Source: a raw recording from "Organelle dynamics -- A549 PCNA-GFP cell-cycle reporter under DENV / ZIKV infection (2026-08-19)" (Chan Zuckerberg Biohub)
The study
A549 human lung adenocarcinoma cells with PCNA endogenously tagged with GFP were left uninfected or infected with Dengue or Zika virus at MOI 5 (70,000 cells seeded per well), then imaged live in 3D on the mantis correlative label-free and light-sheet microscope.

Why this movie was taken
It is one of 25 fields from the dengue well (B3), in a collection following a cell-cycle reporter with and without infection; control (B2) and Zika (B4) wells were filmed too. Nobody chose it for what it shows. Left panel: fluorescence, white = PCNA-GFP, a reporter of DNA replication foci (S phase). Right panel: label-free phase of the same field, one plane. 67 frames, 30 min apart, from 5 to 38 h after infection; 0.227 µm per pixel. No channel shows which cells are infected. Fluorescence is a projection that may not span the cells' full depth, reduced in size, with gamma 0.55 and fixed contrast; the brightest parts can saturate. Bleaching, drift and focus are uncorrected. Fields of one well can overlap, so they are not independent replicates.

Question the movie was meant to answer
In a culture exposed to dengue virus, how do PCNA signal, cell-cycle state and cell appearance behave over time, and does anything change?

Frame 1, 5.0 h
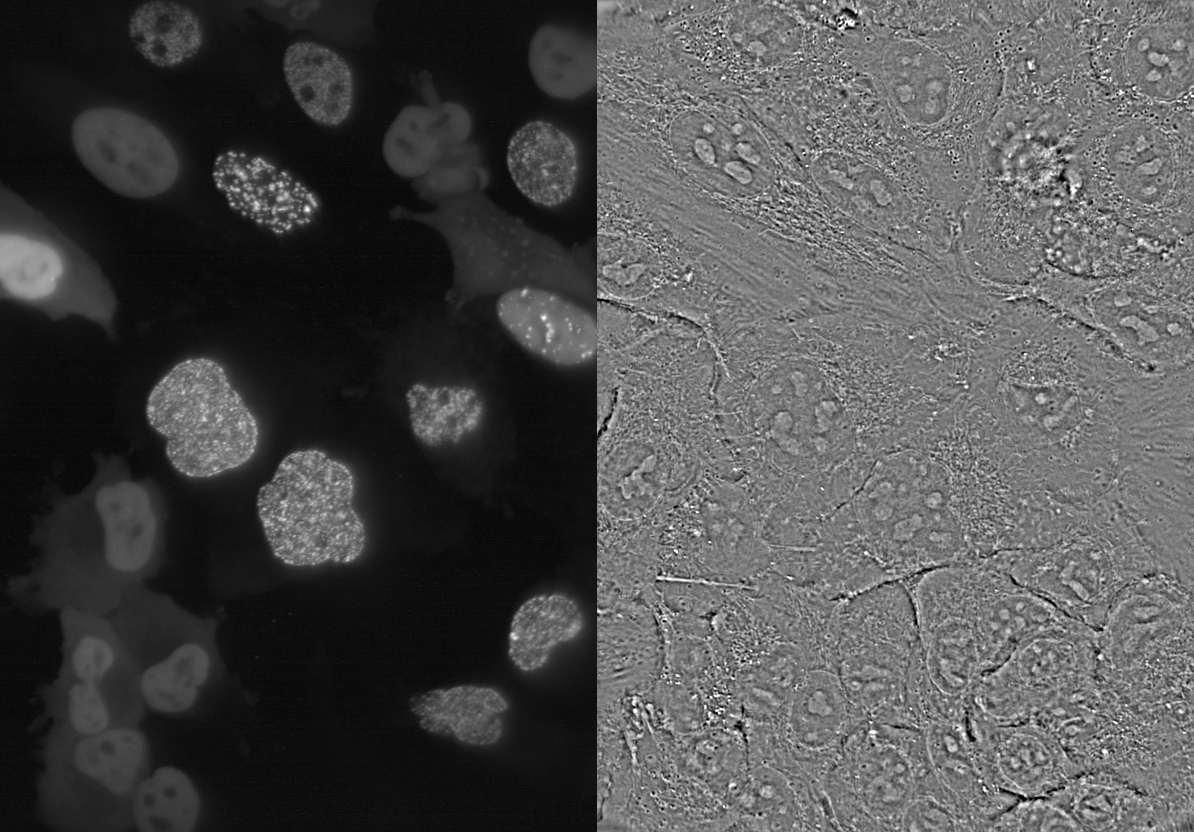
These are human A549 lung adenocarcinoma cells cycling out of step. PCNA is the sliding clamp that holds polymerases on DNA: it gathers at replication sites in S phase and is diffuse in the nucleus in G1 and G2, so foci mark S phase but diffuse signal alone cannot separate G1 from G2. Dengue copies its RNA on ER-derived membranes in the cytoplasm, so an effect on the host cycle could come indirectly, through stress or interferon signalling. A more direct route is possible too, because the viral NS5 protein of some serotypes enters the host nucleus (PMC5021334). The experiment asks whether any such effect appears. At 5 h, infection is probably still at entry and early translation, and no marker shows which cells are infected.

For now the culture is replicating actively. The two large central nuclei are packed with fine foci, as in early to mid S, while an elongated neighbour has fewer, coarser clusters, suggesting a later stage. A nucleus at the edge keeps a few large foci on a diffuse background, probably late S. Others are smooth apart from dark nucleoli, and some also hold PCNA in the cytoplasm. The label-free view shows a near-continuous layer with distinct nucleoli, including many nuclei with no detectable PCNA-GFP, so the reporter samples only some cells. One rough, granular cell with a lobed nucleus may already be unhealthy.

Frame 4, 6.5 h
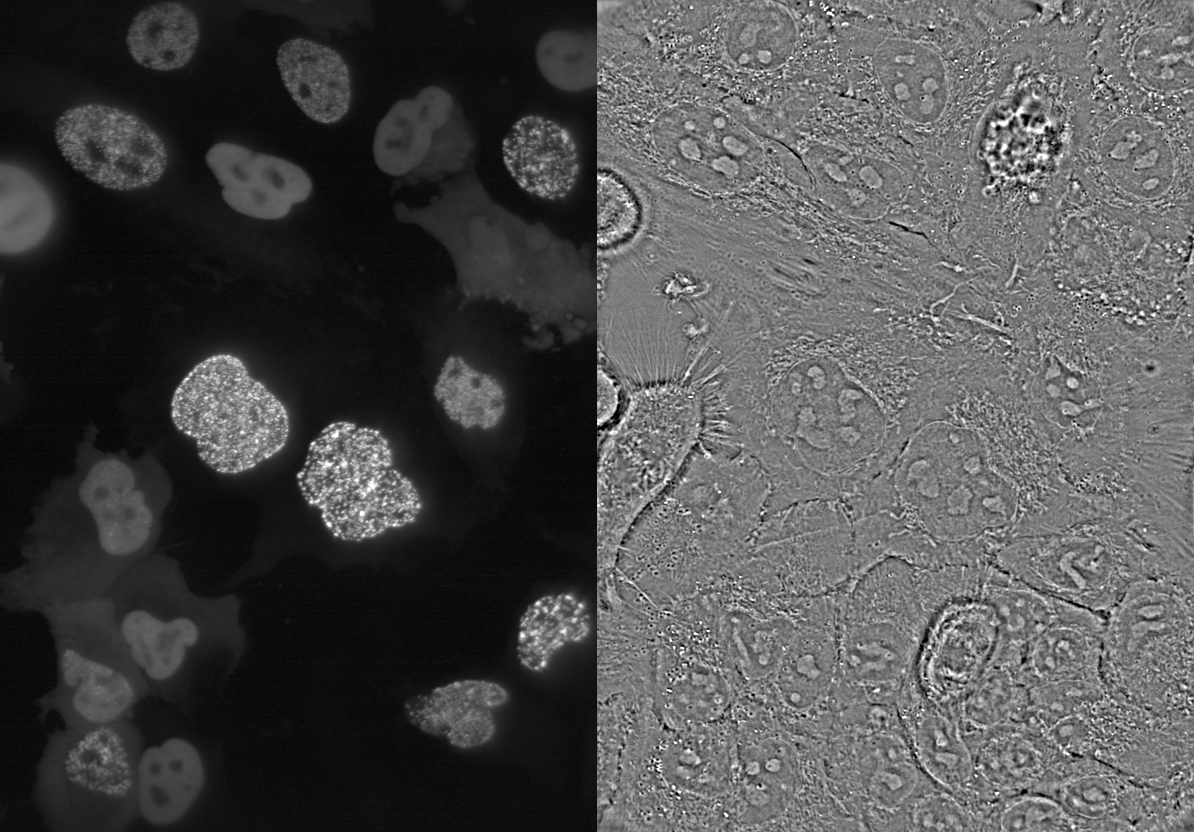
The cell cycle is still running in both directions across S phase: some cells start replicating while another finishes. The elongated cell I called later-stage confirms that reading. Its PCNA condenses into fewer, brighter clusters by 5.5 h, then is diffuse around dark nucleoli by 6.0 h, as the last, probably heterochromatic, DNA is copied, the clamps unload and the cell enters G2. Its upper-left neighbour goes the other way, from smooth through faint speckles at 5.5 h to clear fine foci, so it was in G1 and has fired its first origins. A cell in the lower-left cluster follows by 6.0 h. The lower of the two central nuclei coarsens its foci, moving deeper into S.

At the left edge, the bright cell with cytoplasmic PCNA retracts and is round by 6.5 h, probably entering mitosis; a PCNA-negative cell below also rounds. The granular body becomes compact and blebbed, probably dying, yet the lobed nucleus overlapping it stays smooth, so they may be separate cells. Nothing here indicates a dengue-imposed block.

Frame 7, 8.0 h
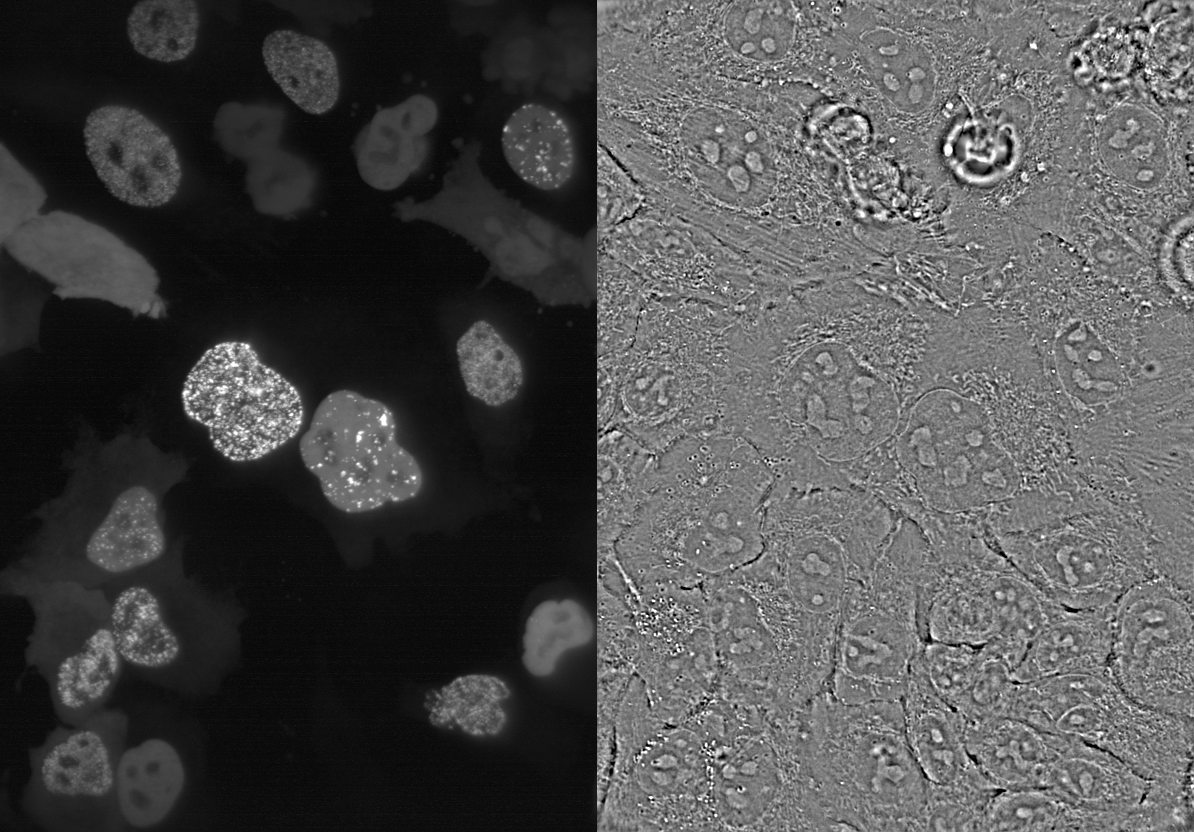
Cells are now passing every major checkpoint in the cycle, so the culture shows no block at 8 h. In the lower central nucleus, PCNA gathers into large clumps by 7.5 h. By 8.0 h it fills the nucleoplasm with only a few foci left, as most clamps unload and the last, probably heterochromatic, DNA is copied. A right-edge nucleus near the bottom completes this by 7.5 h, and one above it nears it. The upper central nucleus coarsens more slowly. In the lower-left cluster, two smooth nuclei gain foci, entering S from G1.

The elongated cell that left S by 6.0 h loses its nuclear boundary by 7.5 h and is two rounded bodies by 8.0 h, probably in cytokinesis. That G2, under about 2 h, is short if my tracking holds. The left-edge cell was indeed mitotic: it has become two spreading cells, with PCNA not yet visibly concentrated in nuclei. A top-right cell also rounds and probably divides. The granular body shrinks further while the lobed nucleus stays intact, favouring separate cells.

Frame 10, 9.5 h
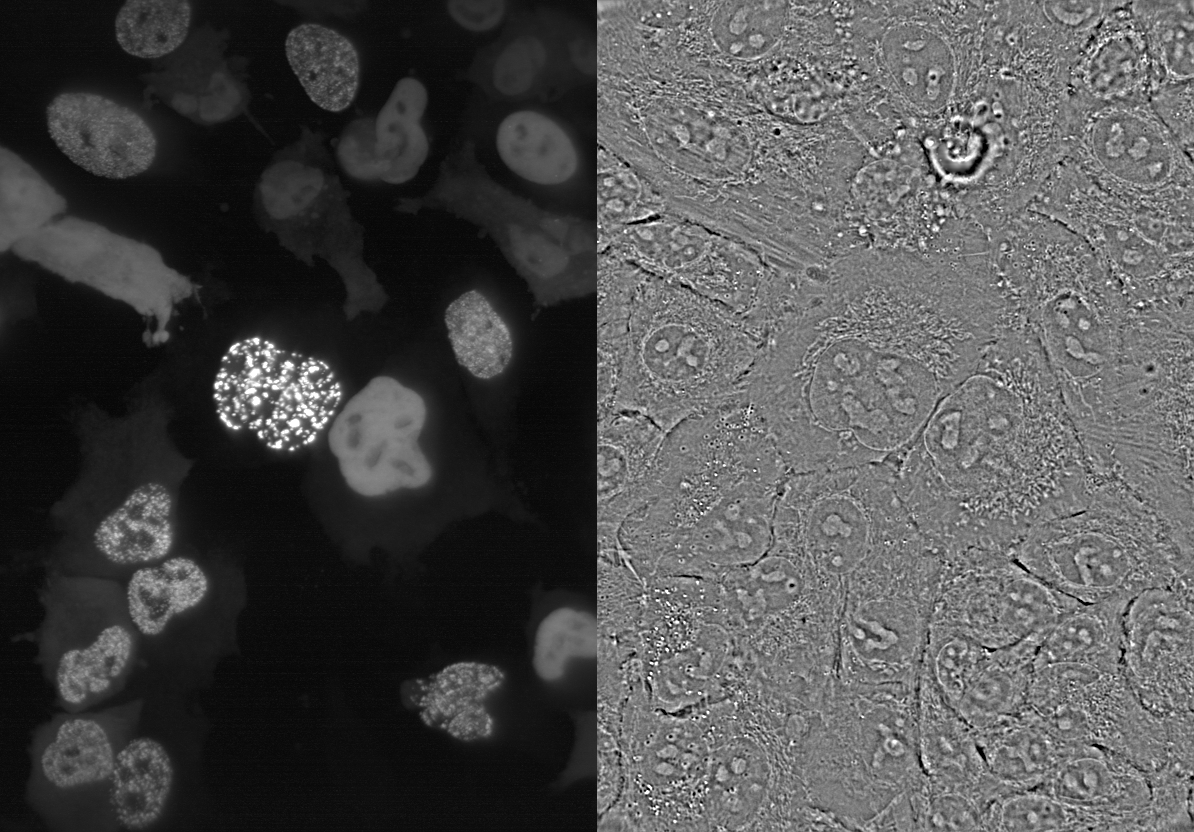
The cells keep moving through S phase. The lower central nucleus ends replication quickly: by 8.5 h it has shed nearly all its foci, and by 9.5 h PCNA is diffuse around the nucleoli, as unloaded clamps return to the nucleoplasm at entry into G2. The late-S nucleus at upper right does the same by 8.5 h. The upper central nucleus instead gathers PCNA into large clumps with little signal between them, so most of its clamp pool is probably engaged in mid-to-late S. In the lower-left cluster, a smooth nucleus gains foci by 9.5 h, and its neighbours show more distinct ones.

The two bodies near the top separate, flatten and regain faint nuclear PCNA, which confirms division; the top-right rounded cells also flatten. The left-edge pair still holds PCNA almost evenly throughout the cell, although label-free shows a nucleus with nucleoli, so nuclear accumulation there is unusually slow if they are daughters. The granular body persists and the neighbouring lobed nucleus reshapes but stays intact. Nothing yet suggests a dengue-imposed arrest.

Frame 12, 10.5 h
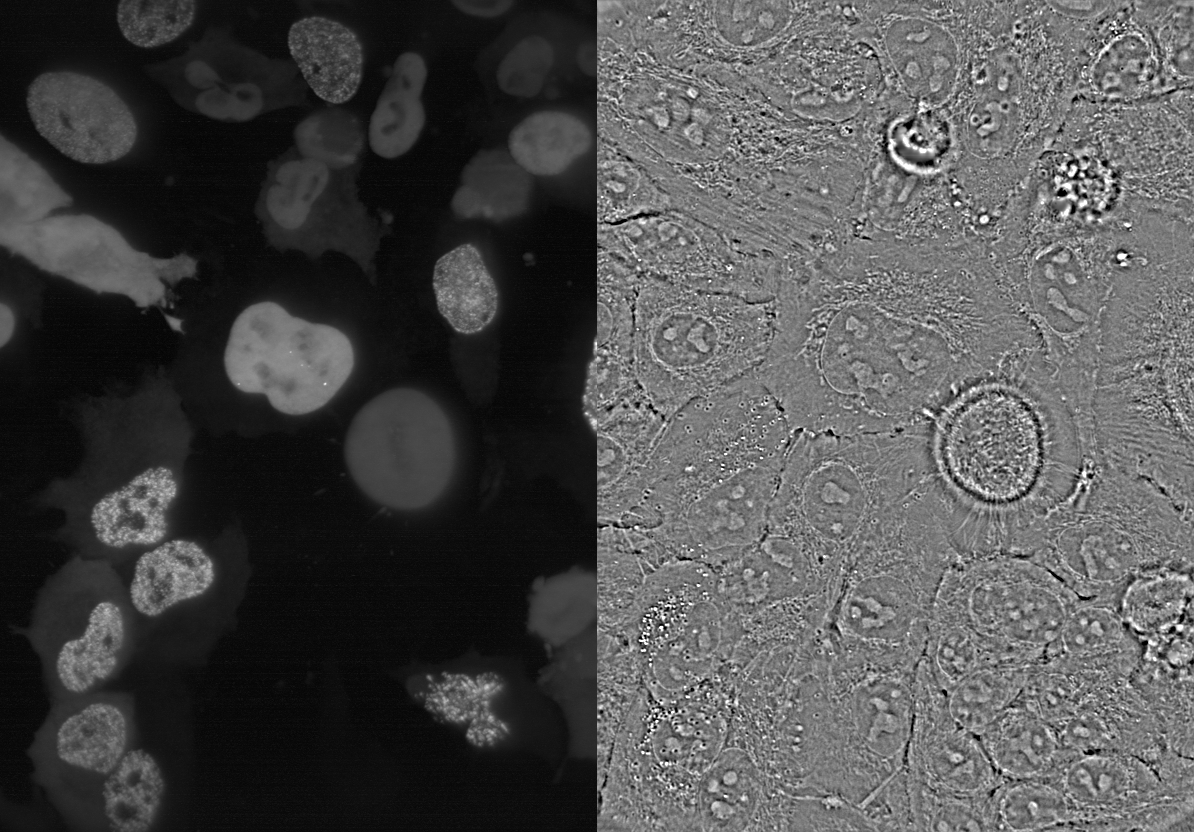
Two large cells complete consecutive transitions: one leaves S phase and the other enters mitosis. The upper central nucleus, with its PCNA in dense clumps at 9.5 h, has scattered foci on a diffuse background by 10.0 h and only a few specks by 10.5 h. Its clamps unload within about an hour as replication ends. Its lower neighbour, free of most foci since 8.5 h, is still a G2 nucleus at 10.0 h. By 10.5 h it is round with retraction fibres, its envelope has broken down and PCNA fills the cell; a faint darker central band is probably the chromosome plate excluding PCNA. This roughly 2 h G2 makes the earlier short estimate more plausible. The right-edge cell also rounds by 10.0 h, then becomes irregular and blebbed, so division is uncertain.

A spread upper-right cell with cytoplasmic PCNA retracts into a heavily blebbed body, probably apoptosis, whose link to dengue is unknown. The dim round body separates from the intact lobed nucleus, strengthening the two-cell reading.

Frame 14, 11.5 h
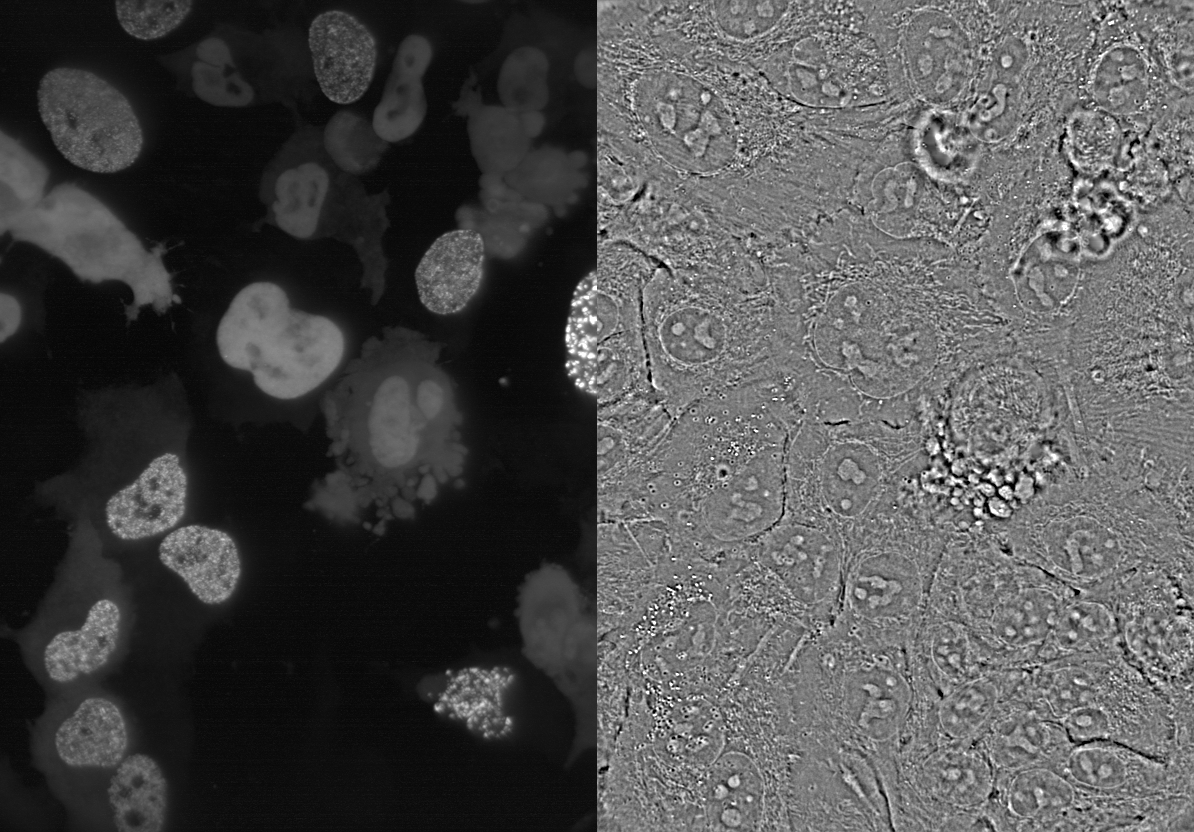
The large mitotic cell leaves mitosis within an hour, but apparently without dividing cleanly. Its rounded body becomes lobed and blebbed by 11.0 h. By 11.5 h it is respreading, with PCNA re-imported into two unequal nuclei that share one continuous cytoplasm. Envelopes have re-formed, so this is mitotic exit rather than simple death. The unequal nuclei suggest chromosome mis-segregation or slippage with failed cytokinesis, though a late furrow or overlapping daughters cannot be excluded. Such errors also occur in uninfected A549 cells, so dengue need not be the cause.

The upper-right cell that finished S by 8.5 h rounds and disperses its PCNA by 11.0 h, again after roughly 2 h of G2. By 11.5 h it is an irregular, blebbing mass beside the probable apoptotic body, so its outcome is unclear. The lower right-edge cell respreads and regains a faint nucleus, so its blebbing was not terminal. The upper central nucleus loses its last specks and is now in G2, while the lower-right nucleus stays in coarse-focus S.

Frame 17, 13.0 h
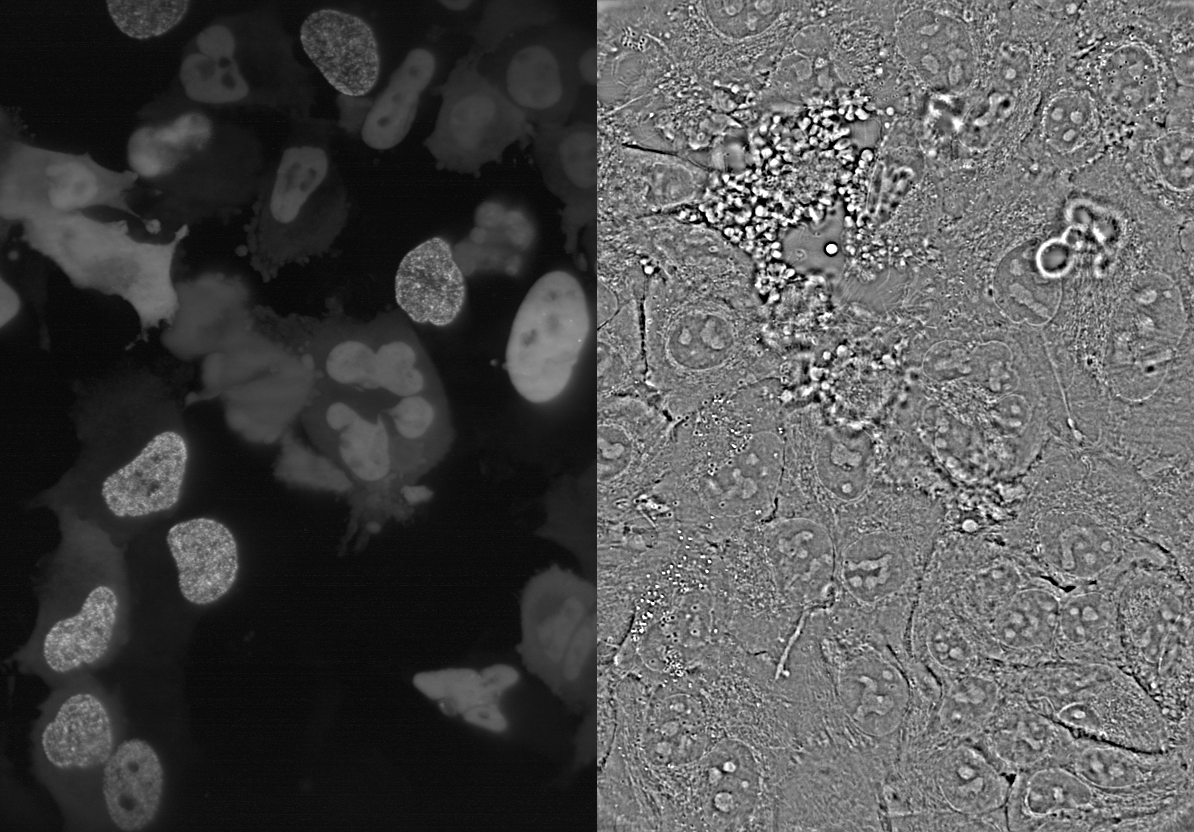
The cells still pass from S through G2 into mitosis, but division is often abnormal. The upper central cell, in G2 since about 11 h, rounds up and disperses its PCNA by 12.5 h, again a roughly 2 h G2. By 13.0 h it is two irregular, blebbing masses, perhaps late cytokinesis. Its lower neighbour flattens with at least three PCNA-filled nuclear lobes in one cytoplasm, two joined by a thin bridge. This favours mis-segregation with failed cytokinesis over overlapping daughters.

The right-edge nucleus sheds its dense foci within 30 min and the irregular lower-right one by 13.0 h, so both enter G2. The upper-right mass left unclear at 11.5 h becomes two spreading bodies with faint nuclei, so it probably divided. The upper cell of the left-edge pair finally concentrates PCNA in a nucleus.

The large upper-left nucleus, still finely speckled at 12.5 h, is replaced by 13.0 h by a vesiculated cell with a small bright PCNA remnant, probably abrupt death. A dengue cause remains unproven.

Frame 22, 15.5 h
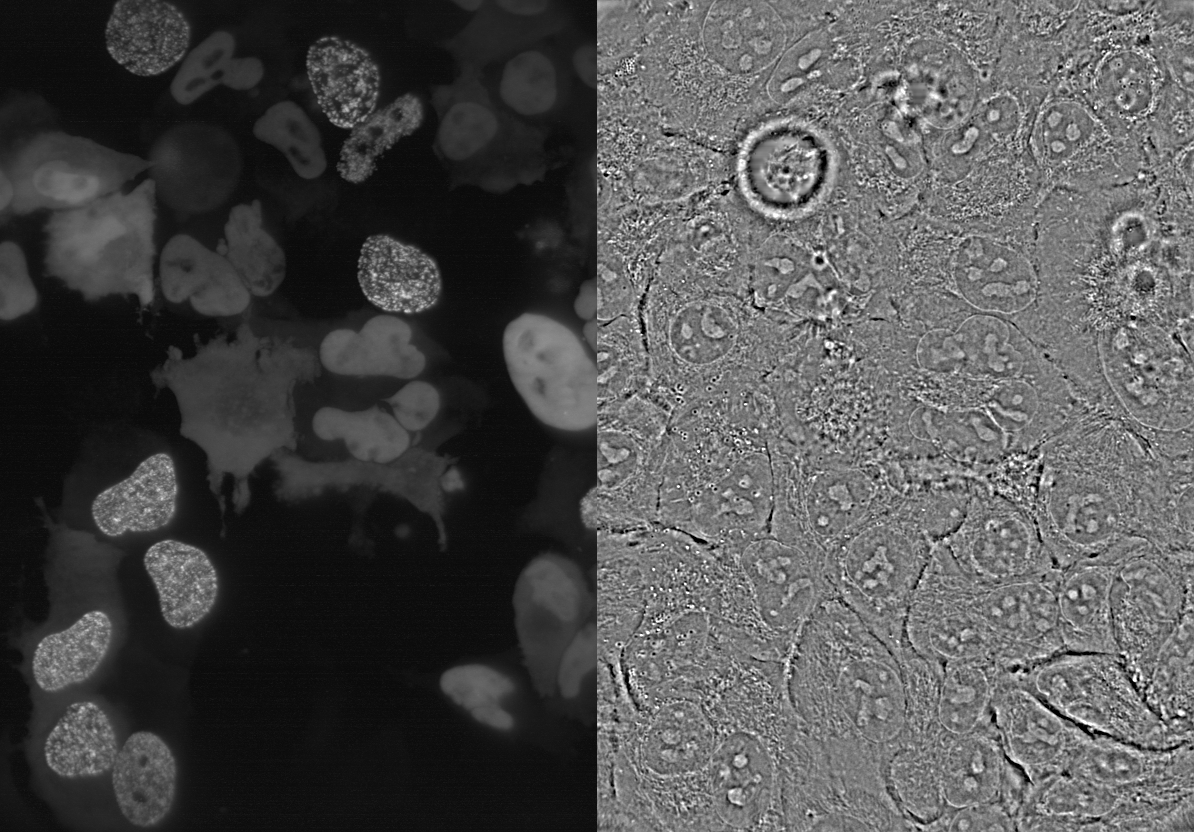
The second central division ends as unevenly as the first, with chromatin apparently kept on one side. Its upper body re-imports PCNA into several irregular nuclei by 14.0–14.5 h, so envelopes have re-formed. The lower body blebs, then spreads with PCNA throughout and no distinct nucleus by 15.5 h. A similar PCNA-filled strip beneath the multinucleate cell also shows no nucleus. Both may be anucleate cytoplasts left by failed chromosome partition, though delayed nuclear import is possible.

Replication continues: the top and central S-phase nuclei coarsen their foci. A smooth elongated nucleus gains patchy, coarse foci between 14.0 and 14.5 h, so it has probably entered S. The abruptness is not odd: the lower-left cells acquired their foci just as fast, and nuclei in uninfected A549 cells filmed alongside also go from smooth to coarse patches within 30 min before turning finer. The two nuclei that left S by 13.0 h have not entered mitosis after 2.5 h or more, so the roughly 2 h G2 is not universal.

The vesiculated cell contracts into a smooth sphere with dim, dispersed PCNA, still probably dying; the right-hand apoptotic body loses most of its PCNA signal.

